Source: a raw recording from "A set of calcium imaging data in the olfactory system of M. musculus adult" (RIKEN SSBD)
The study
In vivo two-photon GCaMP imaging of sensory neurons, their axon terminals in glomeruli, and mitral/tufted cells, comparing activity during nasal airflow (natural breathing, artificial sniffing or continuous flow) and during odors at several dilutions.

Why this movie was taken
It is one trial of a series pairing guaiacol 1:1000 or acetophenone 1:100 with periodic or continuous airflow. Here: acetophenone 1:100, continuous airflow (inferred from file labels; the odor itself may be pulsed). The tissue is olfactory bulb, mitral/tufted cells, inferred to be dendrites in glomeruli; GCaMP variant not recorded. Both panels show the same 509 x 24 µm strip, 0.66 µm per pixel. Top, gray: fluorescence, lightly smoothed. Bottom: dF/F against the mean of 47-52 s, 4 µm blur: black no change, red +30%, yellow +80%, white +150% or more, blue -25%, cyan -50%. 207 frames, 0.106 s apart, each the mean of 3 scans, covering 47.0-68.8 s of a 76 s recording. Odor time is not recorded; about 54 s is inferred from sampled trials of the series. No motion or bleaching correction; detector offset not subtracted; no clock or structure labels.

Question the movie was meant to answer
Does fluorescence change along the strip around the odor under continuous airflow, and if so where, in which direction and for how long?

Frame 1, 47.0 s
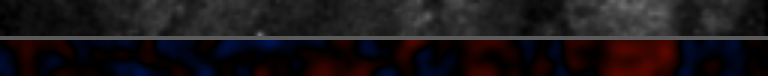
Mitral and tufted cells, the olfactory bulb's output neurons, each send a primary dendrite into a glomerulus, where axons of sensory neurons expressing one receptor type release glutamate onto it. Depolarization and spiking let calcium into the dendrite, and GCaMP reports that rise, smoothed by slow indicator kinetics. Periglomerular and short-axon cells can suppress the same tufts, so odor may raise or lower calcium. Olfactory sensory neurons are also sensitive to air pressure (PMC8007577), and breathing normally packages input into rhythmic bursts; continuous flow removes much of that rhythm, so this trial probes how the output cells handle acetophenone against a steady mechanical drive.

About 7 s before the inferred odor time, the dendrites appear to be at rest with ongoing activity. Resting GCaMP signal is uneven, and its brightest patch, about 70 µm across, is the size of a mouse glomerulus, so it is probably one dendritic tuft cluster. Its calcium signal sits only about 5–10% above its own 47–52 s mean, over roughly two-thirds of the patch, which suggests weak spontaneous or airflow-driven activity, though one time point cannot establish a burst. Elsewhere, weak increases and decreases intermingle without glomerular outlines, as expected from noise around baseline.

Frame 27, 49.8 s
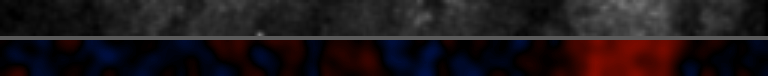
Two glomeruli's mitral/tufted dendrites fluctuate on and off before the inferred odor time. Calcium in the brightest tuft cluster falls about 10% below its mean within a quarter second, recovers to about +10% by 48.8 s, dips to nearly −15% at 49.1 s, then climbs to roughly +12% now. This last rise fills the whole ~70 µm patch and stops at its border, whereas at 47.0 s it covered only about two-thirds. A dimmer tuft cluster, about 270 µm away, has its own rise of about +10% at 49.4 s, when the bright one is near its mean, so the two are not simply moving together.

A sideways tissue shift would pair gains and losses at opposite edges, and a focus drift should touch other patches too, yet most of these vary by only 1–2%; shared activity within each glomerulus is likelier. In other work, mitral and tufted cells are coupled by gap junctions as well as chemically (PMC12637039), which could synchronize dendrites within a glomerulus; airflow-driven sensory input is another possible source. An odor response must exceed these fluctuations to be recognized.

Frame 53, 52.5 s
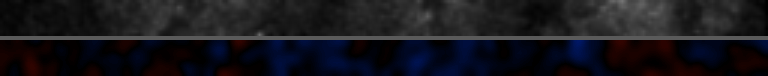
Both glomeruli keep flickering on and off, still before the inferred odor time. Mitral/tufted dendrites of the bright glomerulus fall from about +10% to slightly below their mean by 50.2 s and stay mostly quiet until 51.2 s. At 51.3 s they rise briefly to about +13%, and the dimmer glomerulus rises to about +11% in the same moment; both are back near or below their means by 51.6 s. The bright one then swings from +7% at 51.8 s to −10% at 52.3 s and stands near its mean now. Input or bursting probably starts and stops within each glomerulus, and the joint rise at 51.3 s hints that they sometimes share a source, such as airflow-driven input, though their activity is otherwise only weakly matched.

The dips need not mean inhibition: the 47–52 s mean includes each glomerulus's own rises, so its quiet level falls below zero. The rises are irregular in spacing and size, which argues against a breathing or sniffing rhythm. The dendrites elsewhere show only weak, shifting changes, so no odor-like response has appeared.

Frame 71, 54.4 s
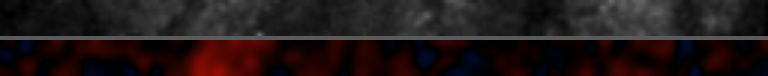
The glomeruli are still only fluctuating, close to the inferred odor time, with no clear odor response. Calcium in the dimmer glomerulus's mitral/tufted dendrites was about 8% below its mean at 54.2 s and now stands roughly 11% above it across some 40–45 µm. A patch-wide rise suggests that its dendrites are depolarizing together, but it reached almost the same level at 51.3 s and again at 53.2 s, before odor. This rise could therefore be another spontaneous episode rather than the first acetophenone-driven release of glutamate; only size and persistence can decide. Gains elsewhere along the strip are no more than about 3%.

The bright glomerulus keeps swinging within its earlier range: about +6% at 52.8 s, −7% by 53.5 s, +9% at 54.0 s, and only weakly raised now. It needs no added inhibition to explain these lulls, because its calcium sinks as low between earlier episodes.

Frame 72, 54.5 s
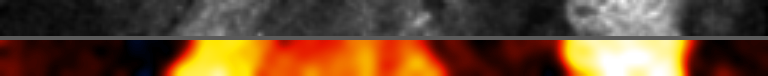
Acetophenone has probably reached the sensory neurons: within one 0.1 s step, the mitral/tufted dendrites of several glomeruli light up together. The bright glomerulus goes from weakly raised to about +100 to over +150% across roughly 80 µm, about ten times its earlier fluctuations of 10–13%. The dimmer one reaches about +80%, and adjoining neuropil on the side toward the bright glomerulus joins at about +40–50%, probably as two or more further glomeruli.

The steep edges, and the tissue between the two active zones staying within about 10% of baseline, argue against a focus shift and for glomerulus-specific input. Sensory axons probably release glutamate in near-synchrony, with regenerative dendritic firing perhaps sharpening the rise. The dimmer glomerulus's weak rise one time point earlier was no larger than its spontaneous ones, so all three zones start together as far as this frame rate can show. Their different sizes may reflect receptor sensitivity, slightly different latencies or both. No clear suppression appears yet.

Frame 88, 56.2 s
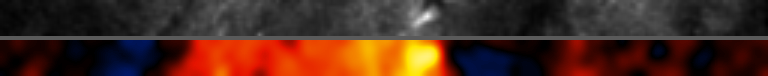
The acetophenone response splits into glomerulus-specific time courses. The bright glomerulus's mitral/tufted dendrites peak near +190% at 54.7 s, then decline with one clear rebound near 55.9 s to near baseline by 56.2 s. Its neighbors across the gap keep firing: they surge at 54.6, 55.4 and 55.9 s, the latter two around +150% in most of the zone, with troughs between and about +35–55% remaining now. The adjoining neuropil nearly collapses at 55.0 s while the dimmer glomerulus, which also peaks above +150%, holds about +100%, supporting separate glomeruli. Weaker patches join: one beyond the dimmer glomerulus pulses from 55.2 s, reaching +29%, and one at the far end, past the bright glomerulus, pulses by about 20% with every surge.

Continued surges elsewhere make simple odor withdrawal unlikely; sensory adaptation, reduced glutamate release or local inhibition probably silences the bright glomerulus. The roughly 0.6 s rhythm is absent before odor and falls at the same times in a repeat of this trial, so an externally timed, pulsed odor stream probably paces it rather than breathing. Tissue just outside the active zones dips weakly between surges, so surround inhibition may contribute.

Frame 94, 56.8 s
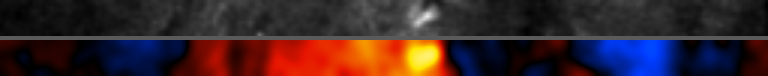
The rhythmic response continues in one group of glomeruli while the bright glomerulus falls silent and probably becomes suppressed. Mitral/tufted dendrites across the active zone surge together from 56.4 s, then decay by 56.8 s. This fourth surge keeps the roughly 0.6 s spacing, as expected if each pulse of odorized air drives one burst of sensory input. Within the zone, the originally dimmer glomerulus now reaches only about +95–115% and falls nearly to baseline first, while its neighbors reach about +150% or more and stay raised longer, so its drive is adapting or more inhibited.

The bright glomerulus skips the surge. Its tuft hovers just below its mean, touches baseline at 56.5 s, then drops to about −20 to −25%, deeper than its pre-odor lulls. Periglomerular or short-axon inhibition following its early burst could do this, as could lost glutamate drive. Only the margin of this tuft toward the active zone still follows the rhythm, rising about 15–20% just after the neighbors surge, so a few of its dendrites or an adjacent glomerulus are probably still excited.

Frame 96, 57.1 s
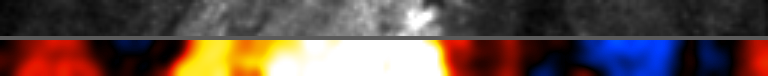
The responding glomeruli surge a fifth time, while the bright glomerulus stays suppressed. Mitral/tufted dendrites nearest the gap rise from about +30–45% to +70–85% at 56.9 s, then reach about +150% or more across some 90–110 µm by 57.1 s. The roughly 0.6 s since the last surge fits the earlier rhythm, so pulsed sensory input still drives them. The original dimmer glomerulus peaks at the same time point but reaches only about +65–85%, consistent with its growing adaptation or inhibition.

At the zone's edge toward the bright glomerulus, a compact bright structure about 20 µm across held about +80–90% through the trough, perhaps a tufted cell body or thick dendrite clearing calcium more slowly.

The bright glomerulus stays near −20 to −25% as its neighbors surge, which favors sustained local inhibition or lost drive over a momentary lull. A patch on the far side of the zone rises to about +25%, as it has with every surge since 55.2 s; its own outline and regular pulses suggest another weakly driven glomerulus rather than chance movement.

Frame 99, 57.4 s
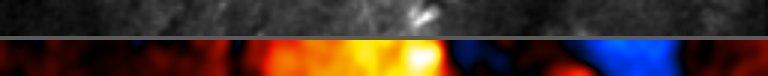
The fifth surge ends, and the responding glomeruli shut down in sequence. The original dimmer glomerulus's dendrites fade first, from about +65–85% at 57.1 s to about +10% now. Those nearer the gap stay above +130% until 57.2 s, then fall to about +50–75%. Sensory input has probably paused between odor pulses, so calcium is being cleared, with local inhibition perhaps cutting spiking further. The earlier fall again suggests weaker drive or stronger inhibition in that glomerulus.

The compact structure at the zone's edge still holds about +120 to +150%, consistent with slow clearance in a cell body or thick dendrite, or with continued firing.

The bright glomerulus stays near −20 to −25% through surge and decay, supporting lasting suppression or lost drive. A small patch at its border toward the active zone reaches about +50% at 57.3 s, then weakens. It peaked like this just after the previous surge as well, about 0.1–0.2 s behind the main zone, so it is probably a separate dendrite or glomerulus edge responding on the same rhythm with a longer latency. The far-side patch also fades with the surge.

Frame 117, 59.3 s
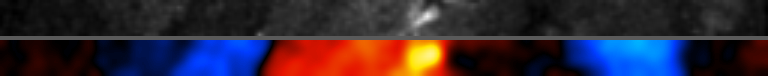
The odor response narrows to one persistently driven zone while a second glomerulus turns from excitation to apparent suppression. The dimmer glomerulus manages only about +15–30% at 57.7 s. From 58.0 s its mitral/tufted dendrites ride below their mean, dipping further at each trough to about −22% now. Its partial recovery with its neighbors' surges could be weak remaining input or scattered light. Adaptation back to rest alone would return it to baseline, so local inhibition or lost resting drive is more likely. In other work, calcium suppression in mitral/tufted cells nearly always came with a fall in glutamate input (PMC8059884), which favors lost drive.

The zone nearer the gap reaches about +150% or more at 57.7, 58.3 and 58.9 s, keeping the roughly 0.6 s rhythm. Its trough floor stays near +25–45% from cycle to cycle, so each odor pulse finds the dendrites in much the same state, with little sign of fatigue. The compact structure likewise holds about +80–90% in each trough.

The bright glomerulus stays near −30% through all three surges. With tissue across the gap near baseline, general bleaching or focus loss explains this poorly; a lasting glomerulus-specific change fits better.

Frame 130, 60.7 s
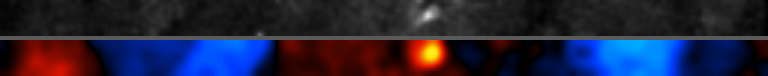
The persistently driven glomeruli complete two more surges, then quiet further than in any earlier trough. Their mitral/tufted dendrites reach about +150% at 59.5 and 60.1 s, the ninth and tenth surges since onset, keeping the roughly 0.6 s rhythm. Between these surges they settle near +35–50%, but by 60.7 s only about +10% remains. Sensory drive may be ending or inhibition strengthening; the next surge is only just due, so the response cannot yet be called over. The compact structure still holds about +80% at its center, again clearing more slowly than surrounding dendrites.

The original dimmer glomerulus stays near −20% through both surges and reaches about −27% now. Scattered light therefore contributes little there, and lasting inhibition or lost drive fits better. The bright glomerulus likewise remains near −30 to −35%.

The far-side patch, which has pulsed with each surge since 55.2 s, reaches about +25% at 59.5 and 60.0 s and rises to +17% again now, when the zone is nearly quiet. This argues against out-of-focus light as its source. It may be a separate glomerulus answering one further pulse of airflow or residual odor that no longer excites the main zone.

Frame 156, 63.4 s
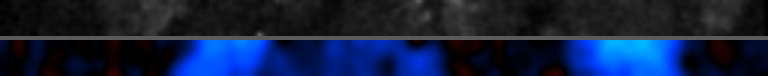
The odor-evoked rhythm stops, and the last driven glomeruli shut down. Their mitral/tufted dendrites fall from about +10% to slightly below their mean by 61.1 s, then stay near −10 to −13% through 63.4 s. Earlier surges left +25–50% even in their troughs, so a surge of that size would have shown here. The acetophenone pulses have probably ended: the rhythm breaks off without weakening first, and it stops at the same time in a repeat trial, which fits removal of the odor better than adaptation.

The compact structure loses roughly half its signal every 0.4–0.5 s, from about +80% at 60.7 s to near baseline by 62.0–62.5 s. This smooth decline favors slow calcium clearance over continued firing. The far-side patch also fades by 61.0 s and does not return, consistent with weak stimulus-linked activity.

The original dimmer glomerulus holds near −28% and the bright one near −34%. Their depression outlasts their neighbors' surges by over 2 s, so moment-to-moment lateral inhibition from those surges cannot alone explain it. Lasting local inhibition, an intrinsic after-effect or lost resting drive remains possible.

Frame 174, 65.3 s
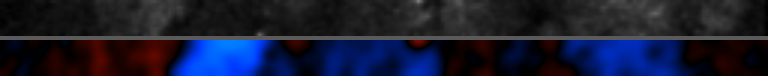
The bright glomerulus begins to recover from its long depression while the dimmer one does not. Its mitral/tufted dendrites rise gradually from about −34% (−40% in the core) at 63.4 s to −25% by 64.7 s, then to about −15% now. This slow climb within the same borders looks unlike its fast pre-odor fluctuations. It probably reflects fading inhibition, recovery from an intrinsic after-effect, or resting drive returning about 9 s after the depression began.

The original dimmer glomerulus holds near −28% throughout, so a shared focus change or bleaching explains the difference poorly. Its depression developed later, so it may recover later, or its inhibition or loss of drive may last longer.

The dendrites of the last driven zone creep up from about −10% toward −5% without a surge, now over 4 s after their rhythm stopped. The weak gains elsewhere come and go, giving no sign of renewed odor drive.

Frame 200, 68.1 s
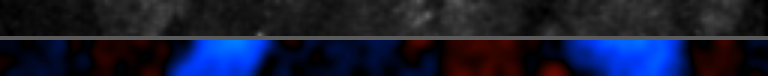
The bright glomerulus loses its partial recovery and sinks back into depression. Its mitral/tufted dendrites hover between about −6 and −20% from 65.4 to 66.9 s, closest to their mean near 65.8 s, then decline over about 1.2 s to roughly −25% now, not quite as low as before. The earlier rise was therefore a temporary episode, not the start of lasting recovery. A repeat of this trial shows a similar slow rise and relapse at nearly the same time, so it is probably part of the after-response to the stimulus, such as waning then returning inhibition or drive, more than a chance spontaneous event.

The original dimmer glomerulus holds near −25 to −28% throughout, which makes a strip-wide focus change unlikely. The dendrites of the last driven zone return from about −5% to near baseline without a surge, so their after-effect is mild and mostly over. A glomerulus-sized patch just beyond the compact structure rises to about +13% at 65.4–65.6 s and again to about +15% at 67.0 s, fading each time, probably independent spontaneous activity. Some 14 s after odor onset, clear depression persists in only two glomeruli.

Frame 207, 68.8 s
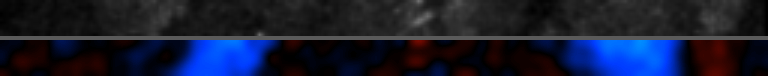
The bright and dimmer glomeruli both end the movie still depressed, about 14 s after the inferred odor onset. The bright one's mitral/tufted dendrites sink a little further, from about −25 to −28% (about −32% in the core), so its brief recovery has left no lasting gain; the dimmer one's hold near −25%. The two depressions have now lasted about 12 s and 10 s, far longer than GCaMP decay. Prolonged inhibition, an intrinsic after-hyperpolarization or lost resting drive could each explain this, and calcium alone cannot separate them. The bright glomerulus's own activity raises its reference, but its pre-odor lulls reached only about −10 to −14%, so simple silence between such episodes accounts for less than half of the deficit; loss of steady drive could supply the rest.

The last driven zone flickers around baseline without a surge. The patch beyond the compact structure brightens again to about +12% near 68.4 s, then returns to near baseline by 68.7 s. Another brief, irregularly timed episode confined to a glomerulus-sized area supports spontaneous activity there rather than a return of acetophenone drive.

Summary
Sensory axons excite mitral/tufted dendrites within glomeruli, local interneurons can suppress them, and GCaMP reports the resulting calcium. Before the inferred odor time, a bright and a dimmer glomerulus fluctuate irregularly by only about 10–13% (47.0–54.4 s). At 54.5 s several glomeruli switch on together, probably because acetophenone-driven axons release glutamate, and they then diverge. The bright glomerulus peaks near +190% at 54.7 s, returns to near baseline by 56.2 s and is depressed by 56.8 s. The dimmer one weakens over successive surges and falls below its mean from about 58.0 s. The zone between them surges every 0.6 s until 60.1 s, with little fatigue, is silent from 61.1 s and then only mildly depressed. The bright and dimmer glomeruli are still about 28% and 25% below their means at 68.8 s, apart from the bright one's partial recovery around 65–67 s. Excitation therefore ends at different times in each glomerulus, and two of them carry a lasting after-effect, from inhibition, intrinsic hyperpolarization or lost glutamate drive.

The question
Yes, fluorescence changes strongly, in discrete glomerulus-sized zones. It rises abruptly at 54.5 s in the bright glomerulus (for under 2 s), the dimmer one (about 3.5 s, declining) and the zone between them, which surges for about 6 s (54.5 and 57.1 s frames). It then falls below the mean in the bright glomerulus from about 56.5 s and in the dimmer one from about 58 s, both outlasting the movie (63.4 and 68.8 s frames). Tissue between the zones changes little, though small patches toward both ends pulse by 15–30%.

A repeat of this trial gives nearly the same time courses. With guaiacol under continuous airflow, the dimmer glomerulus hardly responds and shows no depression, so its response depends on the odor; the bright glomerulus and the driven zone respond to both odors. Odor timing is still inferred, and no blank trial separates odor from the flow change that may come with it. The end of the depression is unseen, and the unsubtracted offset makes absolute amplitudes uncertain.

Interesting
1. The driven zone surges ten times at a mean interval of 0.61 s despite continuous airflow. The rhythm is absent before and after the odor, and its surges fall within about 0.1 s of the same times in the repeat and the guaiacol trial. Pulsed odor delivery is therefore the likely pacemaker; free breathing or an internal oscillator would hardly be so locked. Recording odor concentration and respiration would settle it.

2. Two glomeruli turn from excitation to depression lasting about 10 s or more, starting at different times, while their neighbor barely undershoots. I am confident of the depression, since it repeats across trials, but unsure of its cause. In other work, suppressed mitral/tufted calcium nearly always came with suppressed glutamate input (PMC8059884), so lost drive deserves as much weight as inhibition. Imaging glutamate or sensory terminals, with GABA receptor blockers, could distinguish these.

3. A compact structure at the zone's edge stays bright through troughs and decays smoothly over about 2 s after the last surge, halving every 0.4–0.5 s. It may be a tufted cell body or thick dendrite that clears calcium slowly. I am moderately sure of the slow decay, less of its identity. A z-stack and targeted electrical recording would test both.

